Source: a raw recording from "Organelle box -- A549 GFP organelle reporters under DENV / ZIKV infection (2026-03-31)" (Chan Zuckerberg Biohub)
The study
Live A549 human lung adenocarcinoma cells, each well carrying one GFP-tagged organelle marker, were imaged in 3D every 6 h on an Andor Dragonfly spinning-disk confocal under four conditions: two uninfected wells, dengue virus and Zika virus. The collection allows organelles and cell shape to be compared across conditions.

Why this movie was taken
It is one of 9 fields from dengue well C1 with this marker, not chosen for what it shows; fields may overlap and are not independent replicates. Left: GFP-SEC61B, an endoplasmic reticulum marker, as a maximum projection that may not span the whole cell depth (gamma 0.7, fixed contrast, brightest parts can saturate). Right: label-free phase reconstructed from brightfield, one plane of the same field. 0.352 µm per pixel in the caption; fluorescence is reduced in size. Four frames, at 0, 6, 12 and 18 h after the first; filming began a few hours after virus was added, exact delay and dose not given. No channel reports which cells are infected. Cells can move, divide or detach unseen between frames; bleaching, drift and focus are uncorrected. Uninfected (A1, B1) and Zika (D1) movies share the layout.

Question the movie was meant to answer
In a dengue-exposed well, do the ER marker's distribution and brightness, and the cells' number and shape, change over 18 h, and do they differ from uninfected wells?

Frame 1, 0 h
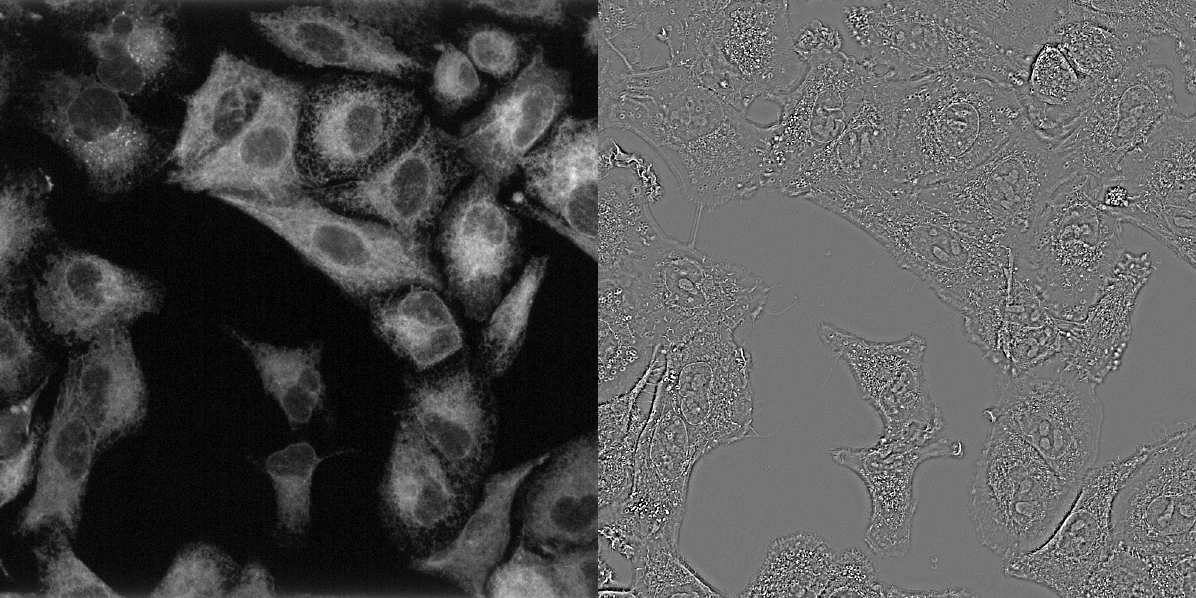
These A549 lung epithelial cells carry GFP on SEC61B, a small tail-anchored subunit of the Sec61 translocon, the channel through which ribosomes feed new proteins into or across the ER membrane. The marker therefore traces a continuous membrane system: the nuclear envelope, dense ER around it and a network of tubules reaching the cell edge. From other work, dengue depends on this organelle: its genome is translated there as one polyprotein threaded into the membrane, viral proteins remodel the ER into replication vesicles, and virions bud into the lumen. The movie asks whether that burden visibly reshapes the ER or costs cells.

A few hours after exposure, most cells keep a well-organised ER, concentrated beside the nucleus and opening into a lacy network in thin margins. Most cells are spread and attached, with nucleoli visible in phase, in a patchy layer around open substrate. A touching pair in the gap could be recent daughters. Cells already differ: some are dimmer, one at the layer's edge has scattered bright puncta, one nucleus is crossed by marker-lined folds, and a few cells are compact and rounded. Expression, thickness or stress could explain this variety; none of it identifies infection, so this is a baseline only for later change.

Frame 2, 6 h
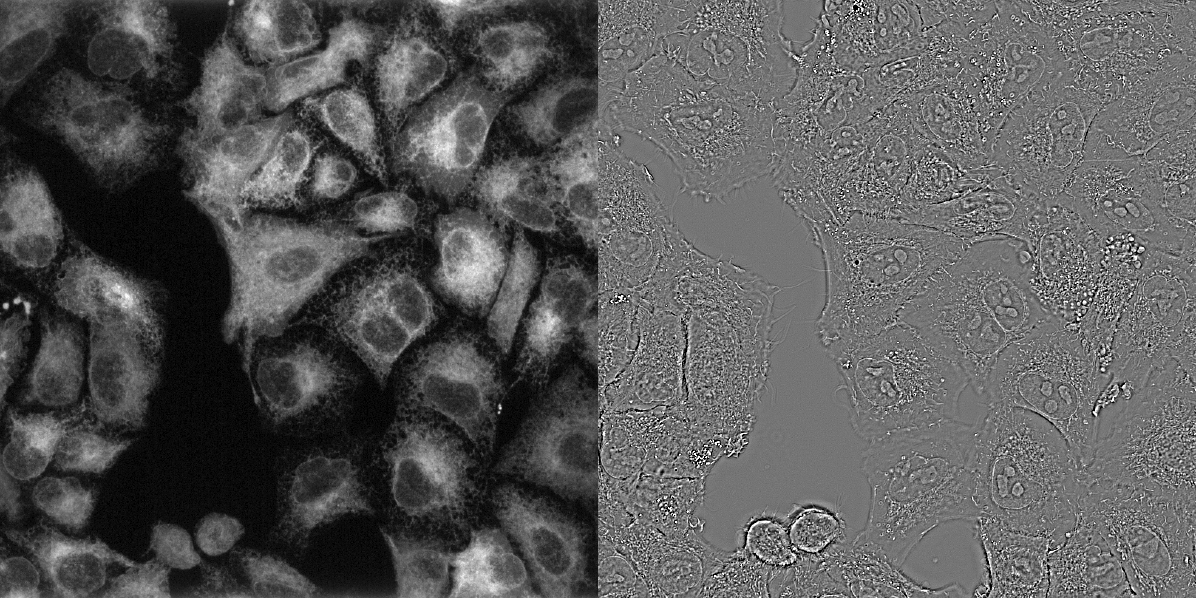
The layer is still growing and spreading, with no field-wide ER collapse or cell loss. More cells now occupy the field and open substrate has fallen from about 22% to 9% of it, through spreading and migration and probably division. Two smooth, rounded cells touching at the gap's edge look like daughters just finishing mitosis, though the division itself fell between frames.

Several cells can be followed tentatively. A compact cell with two abutting nuclei appears to have flattened, its ER opening from a dense mass into a lacy network. The two nuclei share one outline in phase, suggesting a binucleate cell. In a few cells the marker is beginning to gather beside the nucleus, most clearly in one facing the gap and in one with a lobed nucleus. Dengue can expand ER there, but thickness or secretory load could do the same, and the brightest ER is still within the range of uninfected wells at this time. A narrow cell is the exception: its marker has become smooth and uniform, with coarse granules over and around it in phase, a few of which were already there at 0 h. It may be stressed or lie beside a neighbour's remains, but a similar narrow, granular cell occurs in an uninfected well, so it is no sign of infection. None of this is yet specific to infection.

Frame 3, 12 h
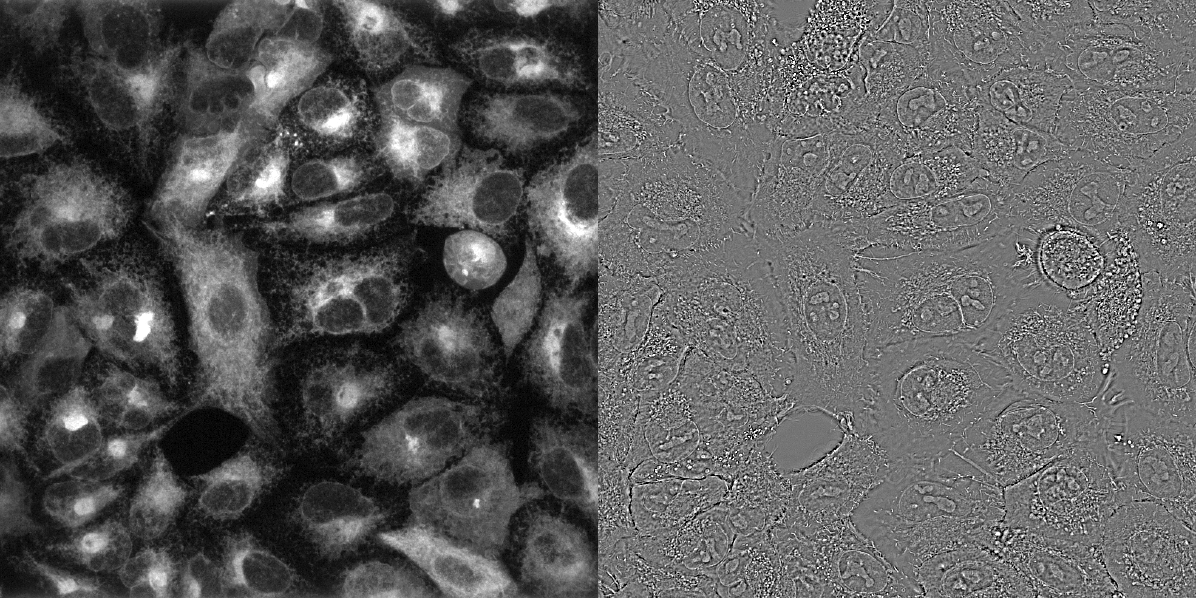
The ER has reorganised in many cells at once. Where the marker in most cells faded gradually outward from the nucleus at 6 h, it now packs into a compact mass on one side of it, sometimes saturated, while lacy tubules persist at the margins. Contrast is fixed, so SEC61B-bearing membrane has probably concentrated there. Uninfected fields with the same marker show no such shift at this time, which makes crowding, cell thickness or marker build-up alone unlikely and favours infection. Dengue packs smooth ER into convoluted membranes (PMC8540793) and, in other cells, gathers ER into perinuclear replication compartments (PMC10754076). So many cells changing within one interval would suit a shared first round of infection maturing, rather than slow spread from cell to cell, though no reporter shows which cells are infected and ER stress could contribute. Not every cell responds: the former gap-edge cell has elongated into the space with diffuse ER and no bright focus, and the binucleate cell shows only patchy, denser membrane against its nuclei.

The layer has nearly closed the gap, so cells are still migrating and spreading. One rounded, granular cell with bright inclusions could be dividing or dying. Its smooth, narrow neighbour remains, still without a clear ER network.

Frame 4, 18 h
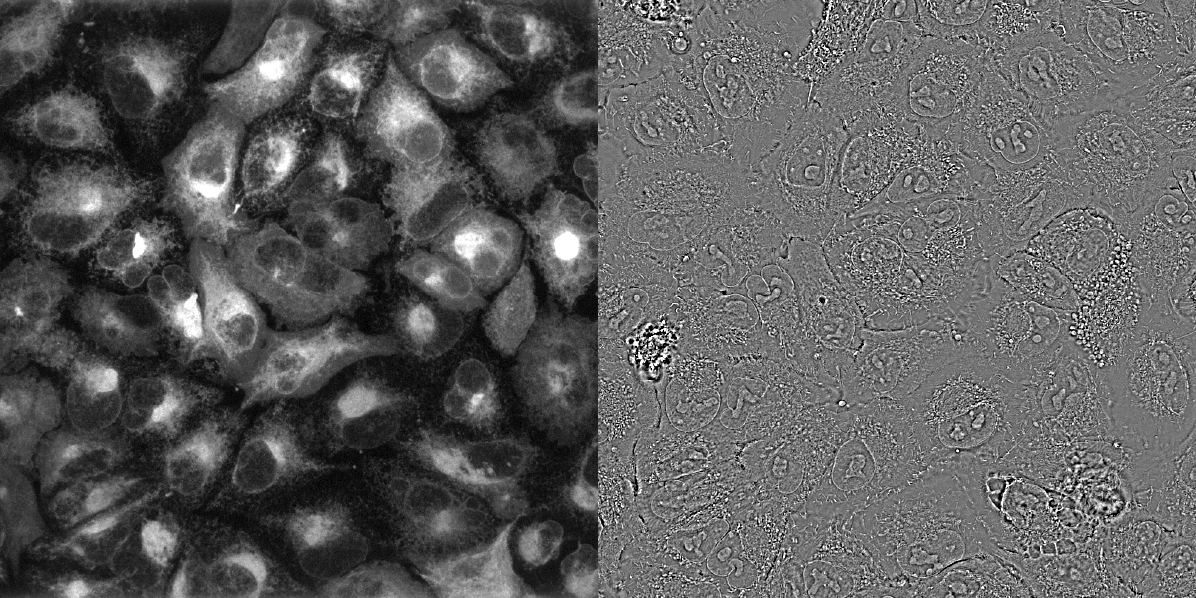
The juxtanuclear ER masses have persisted and now mark much of the layer, so this looks like a sustained reorganisation. Several have become smoother and better bounded, sitting in a hollow of the nucleus or pressed against it, while a fainter ER network still reaches the margins. Membrane is therefore probably being sorted into a dense compartment without the ER collapsing. Uninfected cells with the same marker keep graded, reticular ER at this time even where they are nearly confluent, so stacking caused by the marker alone is unlikely. Dengue-induced membranes are the better explanation, in line with the rise in perinuclear ER signal seen in dengue-infected but not mock-infected cells (PMC9640912). Other cells are dim, with only a small focus or none.

The layer has closed the last gap. Two elongated cells lie where the single gap-edge cell was, possibly its daughters. Both now have denser ER beside the nucleus, and in one it is nearly as bright as its neighbours' masses, so this place in the layer is no longer spared. Flat cells, one with a bright mass, occupy the rounded cell's former site; it may have respread, with or without dividing, but neighbours could also have moved in. Its narrow, smooth neighbour remains attached among coarse granules. New clumped, granular bodies in phase suggest a few cells are dying, without widespread loss.

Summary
SEC61B sits in the ER membrane, where cells make secretory and membrane proteins and where, from other work, dengue translates its polyprotein, replicates and assembles. At 0 h, most of these A549 cells held a graded ER, dense beside the nucleus and lacy at the margins, in a patchy layer around open substrate. By 6 h the layer had spread, a rounded pair suggested recent division, and the ER was still mostly graded, with marker starting to gather beside the nucleus in a few cells. By 12 h many cells had packed marker into bright compact masses on one side of the nucleus, while peripheral tubules persisted. By 18 h these masses remained common, several smoother and better bounded, beside dim cells with little or no focus. The layer nearly closed its gap by 12 h and closed it by 18 h, so migration, spreading and probably division continued. A few clumped bodies at 18 h suggest limited death. Matched uninfected fields do not form these masses, and a second field of the dengue well does, so dengue membrane remodelling is the likeliest cause, though infection was never shown in any cell.

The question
Yes for the ER's distribution, with limits. Compact bright patches rose from 5 at 0 h to 25, 44 and 49 at 6, 12 and 18 h, and from 10 to 40 in a second field of the same well. In three uninfected fields (two from A1, one from B1) they never exceeded 17, and those were mostly the dense parts of bright, reticular cells. One A1 field became nearly confluent without masses, so crowding alone does not make them, and a shared marker makes overexpression alone unlikely. One Zika field also gained compact foci, some as several round bodies per cell. Brightness changed locally rather than overall: the brightest 1% of the ER rose about 1.6-fold here and stayed nearly level in the controls, while whole-field signal rose about 1.5- to 1.6-fold in both as cells covered the substrate. Saturation and projection still prevent measuring total marker. Cell number rose from roughly 35 to more than 50 in view, and open substrate fell from about 22% to none; uninfected fields also filled in, so dengue caused no evident loss or rounding here. Migration and division cannot be separated at 6 h intervals. With one dengue well and no infection stain, a difference between wells cannot be fully excluded.

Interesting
1. Several masses at 18 h sit in a hollow of the nucleus. Packed membrane may be indenting it, or filling an existing notch; uninfected cells without masses also have lobed or notched nuclei, so the mass need not make the hollow. In Zika-infected HeLa cells, ER clusters merge and move toward the nucleus without needing microtubules (PMC10754076). The association is fairly clear, the cause uncertain. Electron microscopy, with dsRNA, NS3 and centrosome staining, could identify the compartment; frequent imaging would show which came first.

2. The gap-edge cell kept diffuse ER at 12 h, when many neighbours had masses, but the two elongated cells in its place at 18 h both have denser juxtanuclear ER, one of them strikingly so. If they are its daughters, the cell was probably late rather than resistant, perhaps through later infection or a delay around division. Confidence is low; lineage tracking followed by viral antigen staining would test it.

3. A narrow cell with smooth marker and coarse granules stays attached from 6 to 18 h, and a similar cell stands close by at 0 h, already with a few granules. A comparable narrow, granular cell occurs in an uninfected well, so this is probably a cell state that does not need the virus, such as stress or lipid or vacuole build-up. Its persistence is likely, its state unknown. Viability, caspase and lipid-droplet dyes with frequent 3D imaging would help.

